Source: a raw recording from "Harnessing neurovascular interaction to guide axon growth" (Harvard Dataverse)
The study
The authors grow microvessels from human brain endothelial cells (hCMEC/D3, unlabelled) and GFP-labelled human brain pericytes in collagen/hyaluronan hydrogels inside microfluidic devices, and examine their barrier properties, among other things. No neurons are described in this assay.

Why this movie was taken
It is one of several stage positions in a barrier assay run with or without thrombin. This high-hyaluronan gel was grown under flow to day 5. According to the file name and paper, 4-kDa FITC-dextran with 10 U/mL thrombin is perfused at 1 µL/min through the gel, outside the vessels. Grey shows 488 nm fluorescence: GFP (bright cells) and dextran (diffuse) share this channel, and dye-excluding cells or lumens look dark. One confocal plane, 59 frames, 60 s apart, 0 to 58 min; 1.66 µm/pixel. Time 0 is frame 1; perfusion onset is unrecorded. Contrast is fixed (gamma 0.7), images are smoothed and shrunk, and the detector saturates over much of the field in some frames. The movie is not registered, so drift can move cells or take them out of plane; an abrupt view change at frame 8 is an artefact (inferred sample or focus shift). The field need not contain a lumen.

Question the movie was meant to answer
How does dextran fluorescence change over time in the gel and inside any vessel lumens when thrombin is present?

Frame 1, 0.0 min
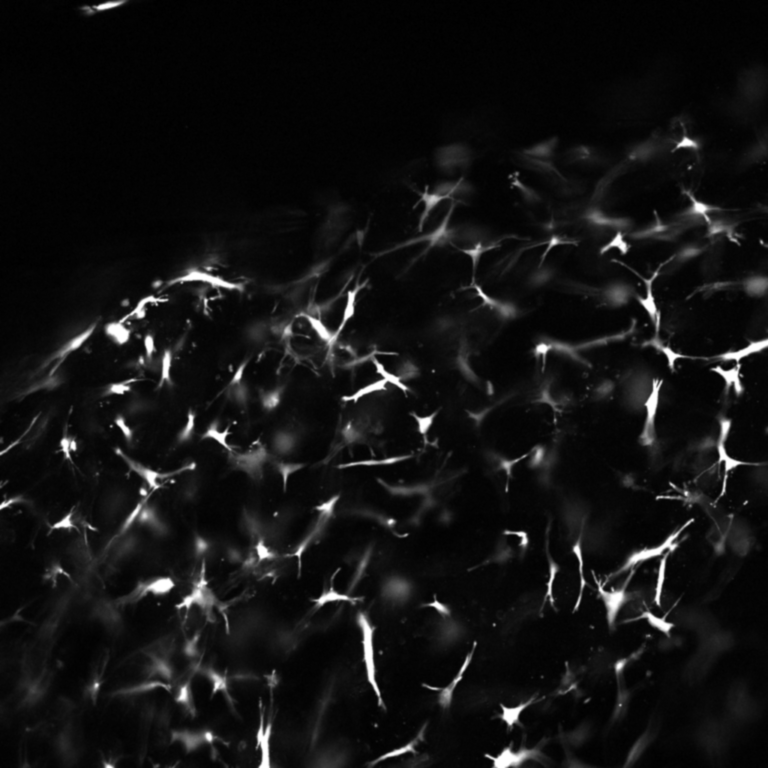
This gel is a model of the brain's microvessel wall: human brain endothelial cells form tubes, and pericytes settle on or between them in a collagen/hyaluronan matrix. Endothelial junctions normally restrict passage between cells, and pericytes in the brain help support that barrier. Here the gradient is reversed: 4-kDa dextran is delivered to the matrix outside the vessels, so a tight wall should keep a lumen dark while the gel brightens. In other endothelia thrombin activates PAR1, and Rho-driven actomyosin contraction then pulls junctions apart within minutes; the test is whether dextran enters lumens here.

At this point the gel seems to contain little or no dextran, since the matrix between cells is nearly black and the signal comes almost entirely from pericyte GFP. After five days the pericytes are spread and branched, many extending thin processes toward neighbours, which suggests they are adherent and have remodelled their surroundings. Some lie elongated along the border of a nearly cell-free region, probably the gel edge beside a fluid channel, where dextran might enter first. The endothelial cells are unlabelled, so dark gaps between pericytes could be lumens, endothelium or plain gel. Only dye filling the matrix can begin to separate these, and barrier state cannot yet be judged.

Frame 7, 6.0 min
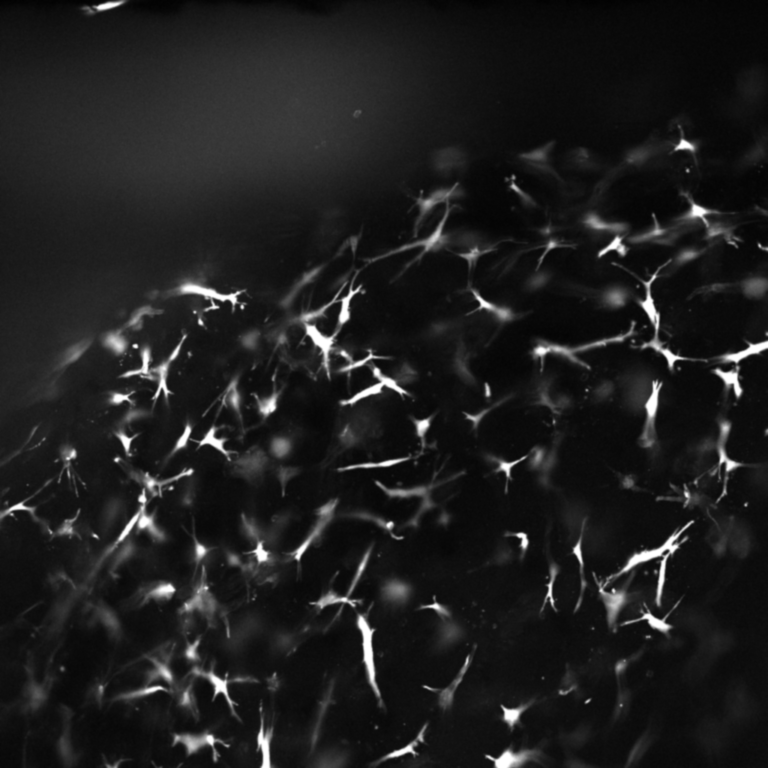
Dextran is now reaching the nearly cell-free region beside the pericyte-rich gel, which supports the earlier guess that this is a fluid channel or another open path for the perfusate. A faint haze appears there by 2 min, weakens, then returns stronger by 6 min, so delivery looks uneven at first. The haze is brightest away from the pericytes and fades toward them, and most of the matrix between cells remains near black. Tracer has probably had too little time, at too low a concentration, to diffuse far in. With so little dye around any vessel, a dark gap says nothing yet about barrier function or thrombin.

Pericytes nearest this side gradually blur or sharpen as neighbours come into view, while those farther along barely change. That pattern suggests the gel is tilting or deforming through the focal plane, perhaps as perfusion pressure builds, rather than pericytes retracting in response to thrombin.

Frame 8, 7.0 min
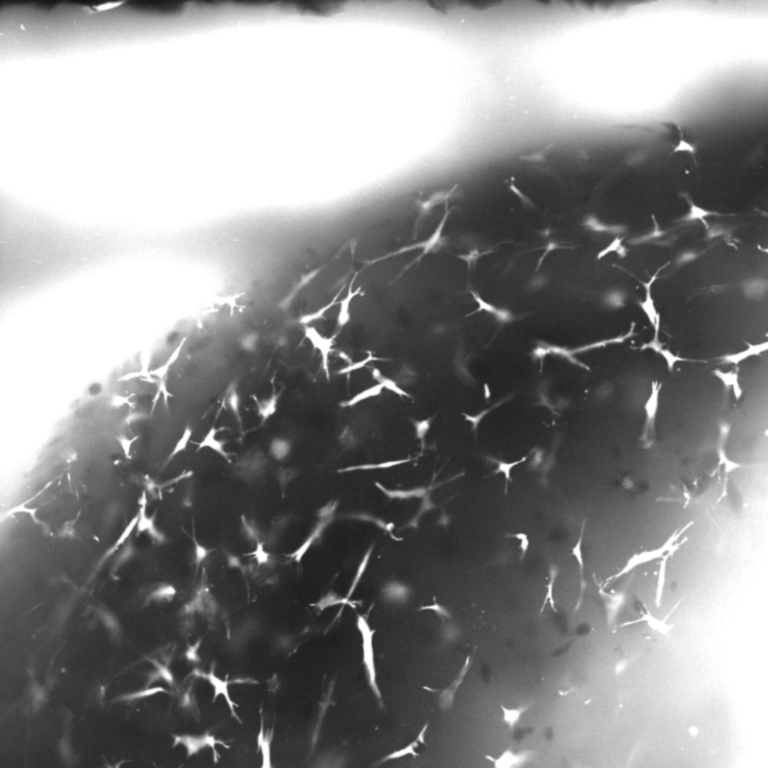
Dextran has arrived in force, flooding the cell-free side to saturation and also approaching from the opposite side of the pericyte-rich gel. The open region therefore does behave as a perfusate path, though it is not the only route in. A dimmer band between its saturated lobes suggests incomplete mixing. Pericytes move only about 2 µm in this minute and most keep their focus, so the abrupt change of view is mainly dye arriving rather than the sample jumping. With one frame per minute and saturation, I would still not take a rate from this step.

Within the gel, brightness falls toward the centre. The rise spans hundreds of micrometres in a minute, too far for 4-kDa dextran to diffuse, so flow or glow from dye outside the plane probably contributes.

Small, dark, GFP-negative bodies now stand out at both dye-rich margins, probably unlabelled endothelial cells excluding dextran. That reports intact membranes rather than tight junctions. No clearly bounded dark lumen appears, so thrombin's effect remains untested here, and many earlier dark gaps were probably just unfilled gel.

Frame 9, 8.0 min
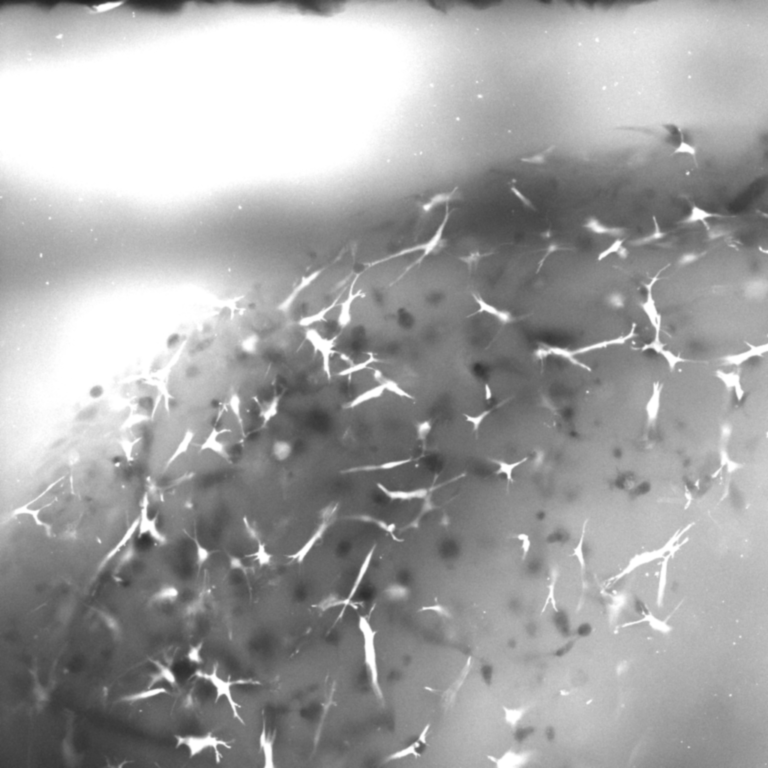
Dextran now fills the matrix around most cells, so the pericyte-rich gel becomes a usable barrier test. The centre brightens within a minute while the saturated side opposite the channel falls to mid-grey, as though a concentrated front passed inward and spread out. Pressure-driven flow through the gel probably carried much of it, since diffusion alone looks too slow. The lower-left gel and a strip along the upper gel border stay dimmer, so that border is probably not the main entry route.

This filling reveals many more dye-excluding, GFP-negative bodies across the gel, mostly round or short and tailed, some touching pericytes. They are probably endothelial cells, many single or in small clusters. A few blurred dark bands, at lower left and near the upper right edge, could be cords or vessels, but none shows a resolved wall and lumen.

Thrombin presumably arrives with the dextran, yet pericytes keep their shape and position. Any endothelial response cannot be judged yet.

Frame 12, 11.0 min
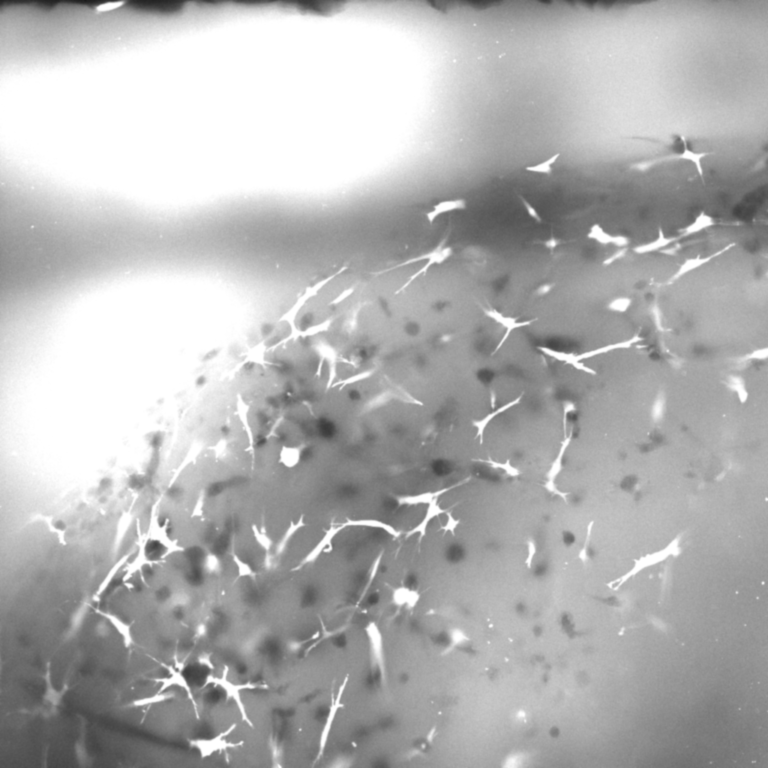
Dextran is now equilibrating through the matrix rather than surging. The centre and lower-left gel brighten modestly each minute, the saturated zone at the channel side creeps inward, and the far lower-right side eases down from its earlier peak. Over three minutes 4-kDa dextran could diffuse roughly 200 µm, so diffusion with slow interstitial flow can probably account for the filling of the gel, unlike the earlier jump. At the far lower right, pericytes leave the plane and fine specks change place from minute to minute, so the plane there probably now cuts open fluid beyond the gel edge, a second path for perfusate.

Against the brighter gel, GFP-negative bodies stay dark, so over this interval they still exclude the tracer. Several lie against pericytes, notably one beneath a star-shaped pericyte in the lower-left gel, whose arms seem to embrace it. The larger ones look too wide for single cells, so they could be endothelial clusters or tubes cut across. The lower-left band also remains dark and is now the better vessel candidate, though no wall is resolved, so a solid cord fits equally well.

Pericytes sharpen in the left and centre while others fade at right, and the gel shifts about 10 µm as the cell at the far channel edge stays put. That indicates gel movement through the focal plane, not cell contraction. Nothing yet shows thrombin opening a barrier.

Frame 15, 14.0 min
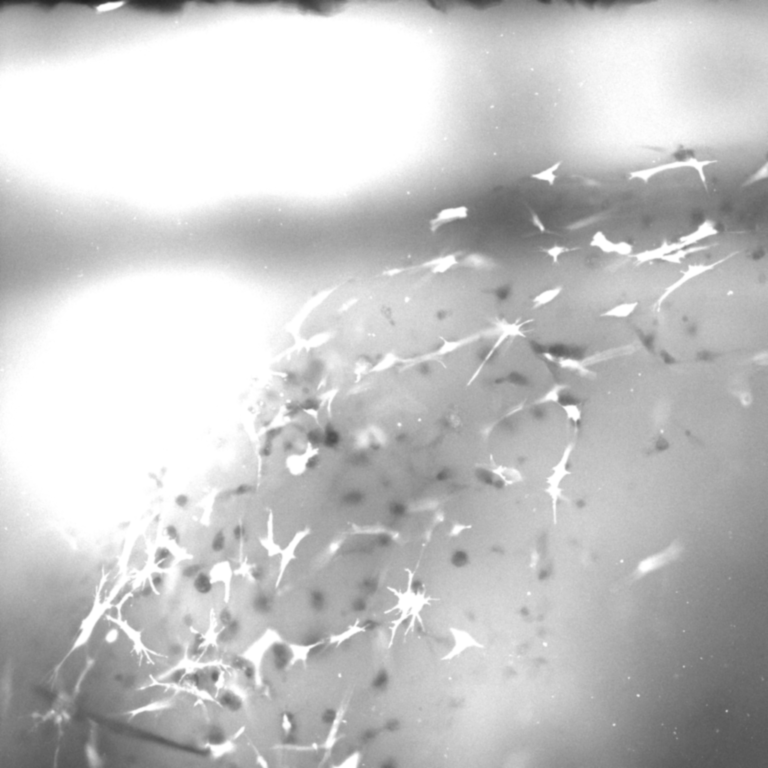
Dextran keeps loading the gel from the channel side: the saturated front moves farther in and the centre brightens modestly each minute, with no new surge. Diffusion with slow interstitial flow still fits. The open far lower-right side now behaves differently, dimming clearly from 13 min while the gel beside it still brightens. Dye-poorer perfusate passing along that side could explain this, since specks there keep changing place; the focal plane leaving a dye-rich layer is the alternative.

The gel is probably also deforming under perfusion. Its pericytes shift about 12 µm together, away from the channel, while a cell at the far channel edge stays put, and focus travels through many cells at once. The pericyte arms that seem to appear, as on a star-shaped cell near the centre, are therefore mostly coming into plane rather than growing.

The wide dark body beside the lower-left star-shaped pericyte now gives way to smaller dark bodies, which favours a compact endothelial cluster over a long tube running through depth. Another pericyte cradles a dark body nearby, so such contacts recur. Dark bodies at the channel margin are swamped by the saturated signal, which is not evidence of leak. The lower-left band stays dark and sharpens into a narrow, nearly straight strand, but no wall separates a lumen from a cord or gel crease. No thrombin-induced opening is detectable.

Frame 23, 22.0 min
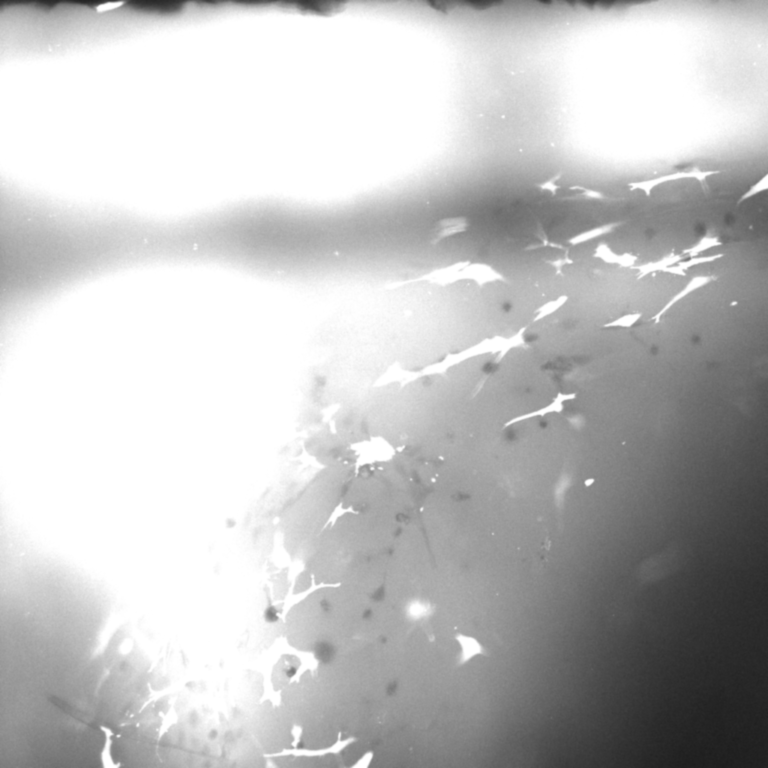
The dextran gradient keeps steepening. The saturated front pushes deeper from the channel side and engulfs the lower-left pericytes, while the open far lower-right side goes on dimming, fastest between 15 and 17 min, and bottoms out near 20 min. The lower-centre gel next to it dims too, so the loss reaches into the matrix. It spans hundreds of micrometres in a few minutes, probably too fast for diffusion. Dye-poor fluid passing along the far side could explain it, and so, in part, could the focal plane leaving a dye-rich layer.

Pericytes near the upper right keep shifting away from the channel, by nearly 20 µm and mostly before 20 min, so the gel is probably still deforming, though more slowly. The central star-shaped pericyte loses its arms and ends as a blurred round spot; neighbours blur or sharpen alongside it, favouring defocus over thrombin-driven retraction, though rounding is not excluded.

Several GFP-negative bodies vanish with this focal shift, while others still exclude dye. The lower-left strand fades only late, amid defocus and spreading glare, so its fading cannot be called a leak.

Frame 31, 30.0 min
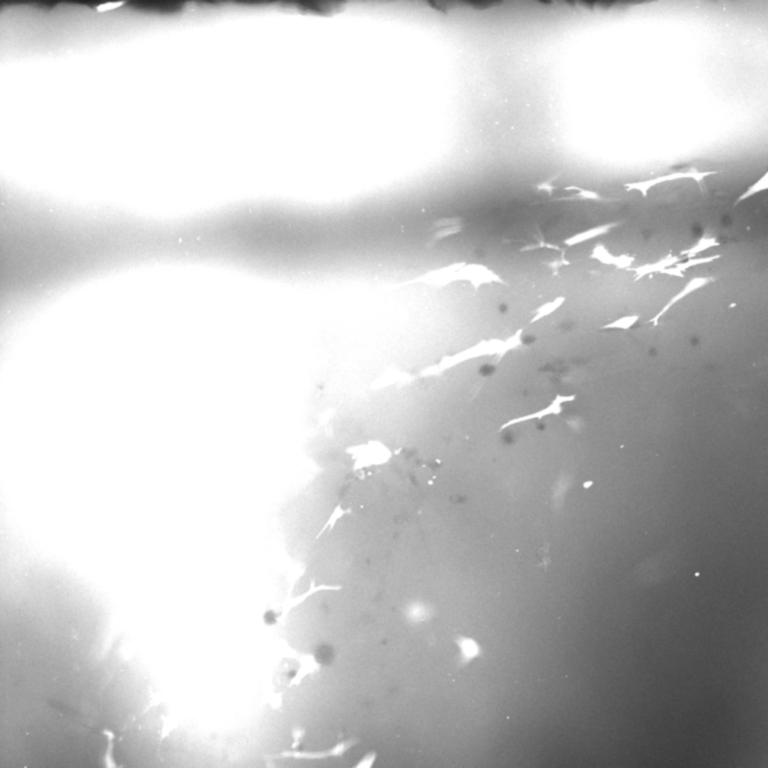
Dextran is now returning to the open far lower-right side, which brightens steadily each minute, so the steepening seen earlier has partly reversed there. Dye-richer perfusate probably drives this, since the region is fluid rather than cell-bearing gel, although focal drift may contribute. The middle of the gel does not simply follow: it dims slightly at 25 to 26 min and recovers by 30 min. On the channel side the saturated zone advances only a little more but swallows most lower-left pericytes, hiding whatever barrier lies there.

Around the long spindle pericytes, rounded GFP-negative bodies stay dark, so these probable endothelial cells still exclude tracer after more than 20 minutes in dye. In the lower-centre gel, small dark bodies fade while nearby pericytes blur, which favours defocus over leakage. The lower-left strand has nearly disappeared alongside a blurring pericyte, so it remains uninformative.

The gel has almost stopped moving: its pericytes and dark bodies shift together by less than 5 µm in eight minutes while the far-edge cell stays put. Sharp pericytes keep their shape; no thrombin-induced contraction or lumen filling is demonstrable.

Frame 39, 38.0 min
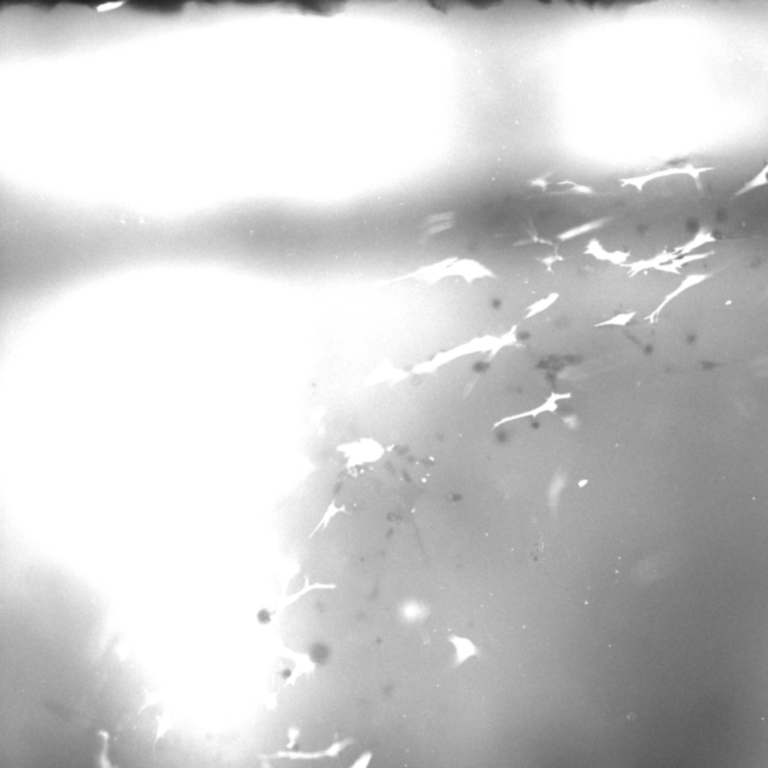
Dextran makes a brief extra advance and then resumes slow spreading. At 32 min the middle and lower-centre gel brightens within a minute and the saturated zone widens slightly, then most of this subsides by 34 min with no matching jump in focus. A small flow pulse, weaker than the burst near 7 min, probably passed through. The open far lower-right side brightens throughout, gradually narrowing its deficit with the centre, so the field ends more even outside the saturated zone. A boundary set by detector saturation cannot show whether dye beyond it has reached steady state.

Near the upper spindle pericytes, a branched GFP-negative cluster turns darker and sharper, and tailed bodies appear beside it. In the lower-centre gel, faded small bodies return with thin dark strands, possibly endothelial processes or sprouts. A nearby pericyte sharpens as well, so refocusing explains this better than growth or barrier recovery, and it supports defocus rather than leakage as the cause of the earlier fading.

Gel pericytes shift together by up to about 10 µm toward the saturated side while the cell at the far channel edge stays put, so the earlier displacement has begun to reverse. They show no obvious contraction. Excluded dye reports intact cells; without a resolved lumen, thrombin's effect on junctions remains untested.

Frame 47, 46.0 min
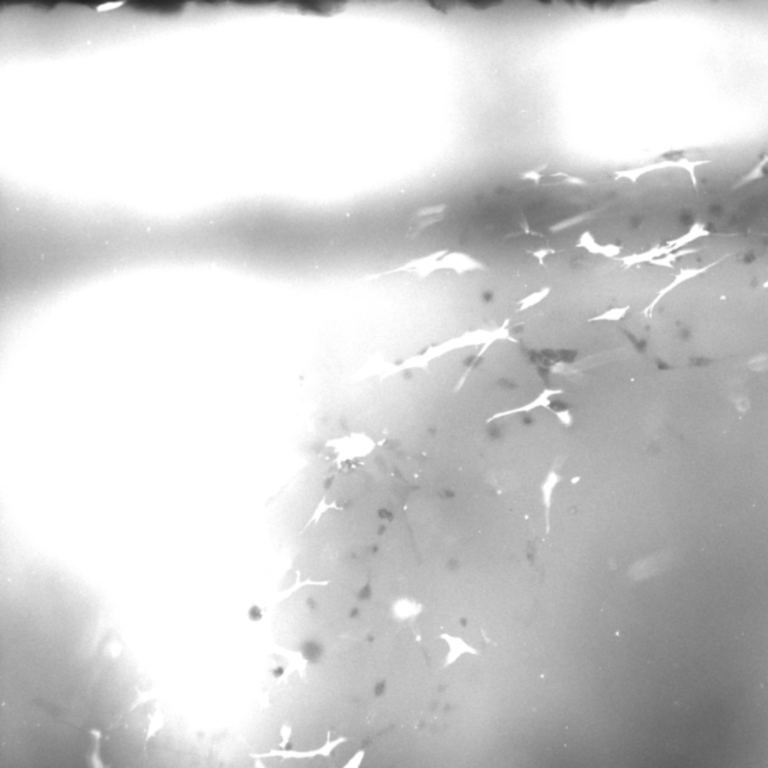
Dextran is approaching a slowly changing distribution: the open far lower-right side and the gel beside it brighten a little more while the saturated boundaries barely move. Perfusate still loading the far side, with diffusion and slow interstitial flow inside the gel, would produce this.

More GFP-negative bodies are clearly dye-excluding now, after about 38 minutes in filled gel. The branched cluster beneath the long spindle pericyte darkens and looks like several closely packed cells, tailed bodies farther along the gel show thin connecting processes, and a dark body stands out against the arm of a neighbouring pericyte. Endothelial cells linking into cords would look like this. The change is gradual, and a hazy mid-gel pericyte sharpens to show a thin tail over the same minutes, so cells coming into plane explain it better than growth.

Gel pericytes and dark bodies shift together by 10 to 15 µm, toward both the saturated side and the channel, while the far channel-edge cell stays put. This continues to reverse the earlier displacement, suggesting gel relaxation rather than migration. Pericytes show no clear contraction, and with no resolved lumen, thrombin's effect on junctions remains untested.

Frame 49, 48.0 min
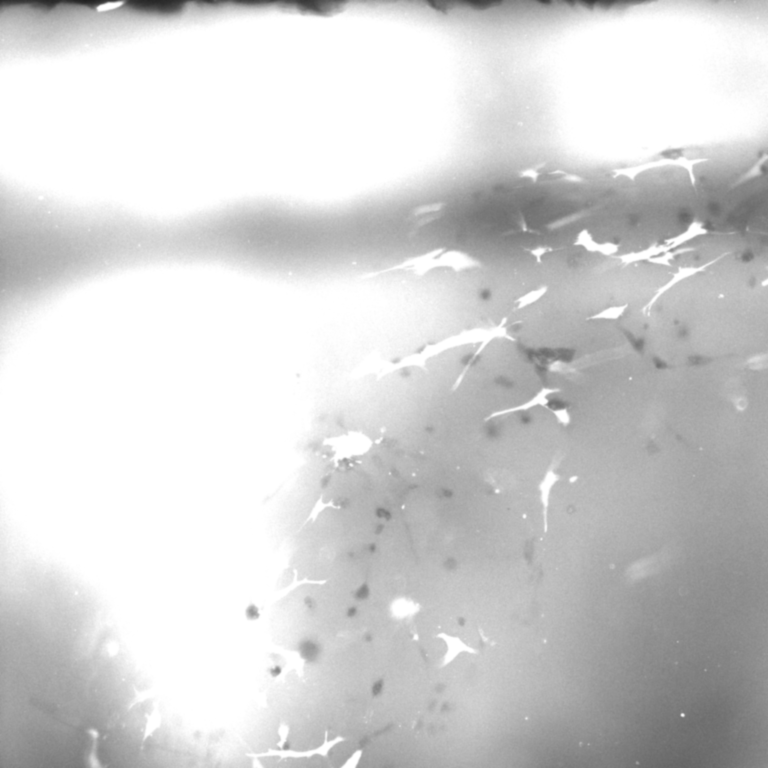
The dye is loading slowly and no new dextran surge arrives. The open far lower-right side and the gel next to it brighten slightly again while the saturated boundaries hold still, so the remaining deficit is still being filled, probably by perfusate on the far side and by diffusion within the matrix.

The gel keeps relaxing as a body. Pericytes and GFP-negative bodies together move a few micrometres toward the saturated side, and slightly toward the channel, while the far channel-edge cell stays put. Because a pericyte and the dark bodies beside its arm keep their spacing, this is matrix movement carrying cells, not migration or contraction.

The branched cluster beneath the long spindle pericyte stays dark and is a little crisper, probably from the same slow refocusing. These probable endothelial cells therefore still exclude tracer after about 40 minutes in dye. That says their membranes are intact; with no resolved lumen, it says nothing about whether thrombin has opened junctions.

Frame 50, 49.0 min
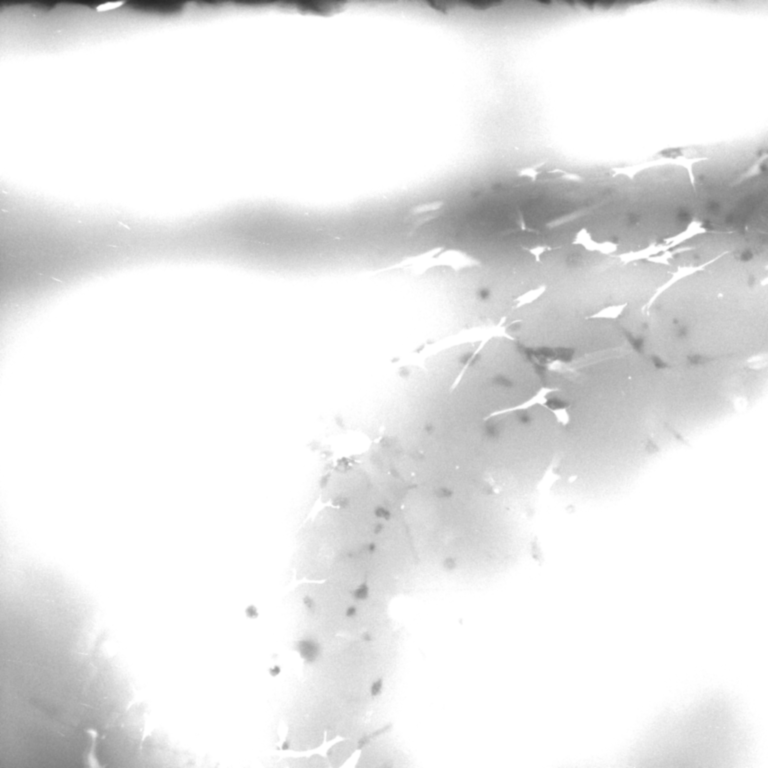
A second bulk surge of dextran has arrived on the open far lower-right side, ending the slow loading, and it overlaps the adjoining gel. Within one minute the tracer saturates a region hundreds of micrometres across, too far for diffusion, yet cells in the remaining gel move only 1 to 2 µm and keep their focus, so a sample or focal shift is unlikely. Pressure-driven flow along the far side, much like the burst near 7 min, fits better, though glow from dye above or below the plane could contribute. The extreme corner stays dimmer, so dye did not simply sweep in from there. The channel-side front also creeps inward, and short streaks appear in the dimmer strip, possibly particles carried by faster flow.

The new zone has a diffuse edge with no endothelial wall, so it does not look like a filling lumen. Pericytes and dark bodies vanish there under saturation, not by demonstrable retraction or leak; those outside it keep their shape and still exclude dye. Thrombin's effect on junctions remains untested.

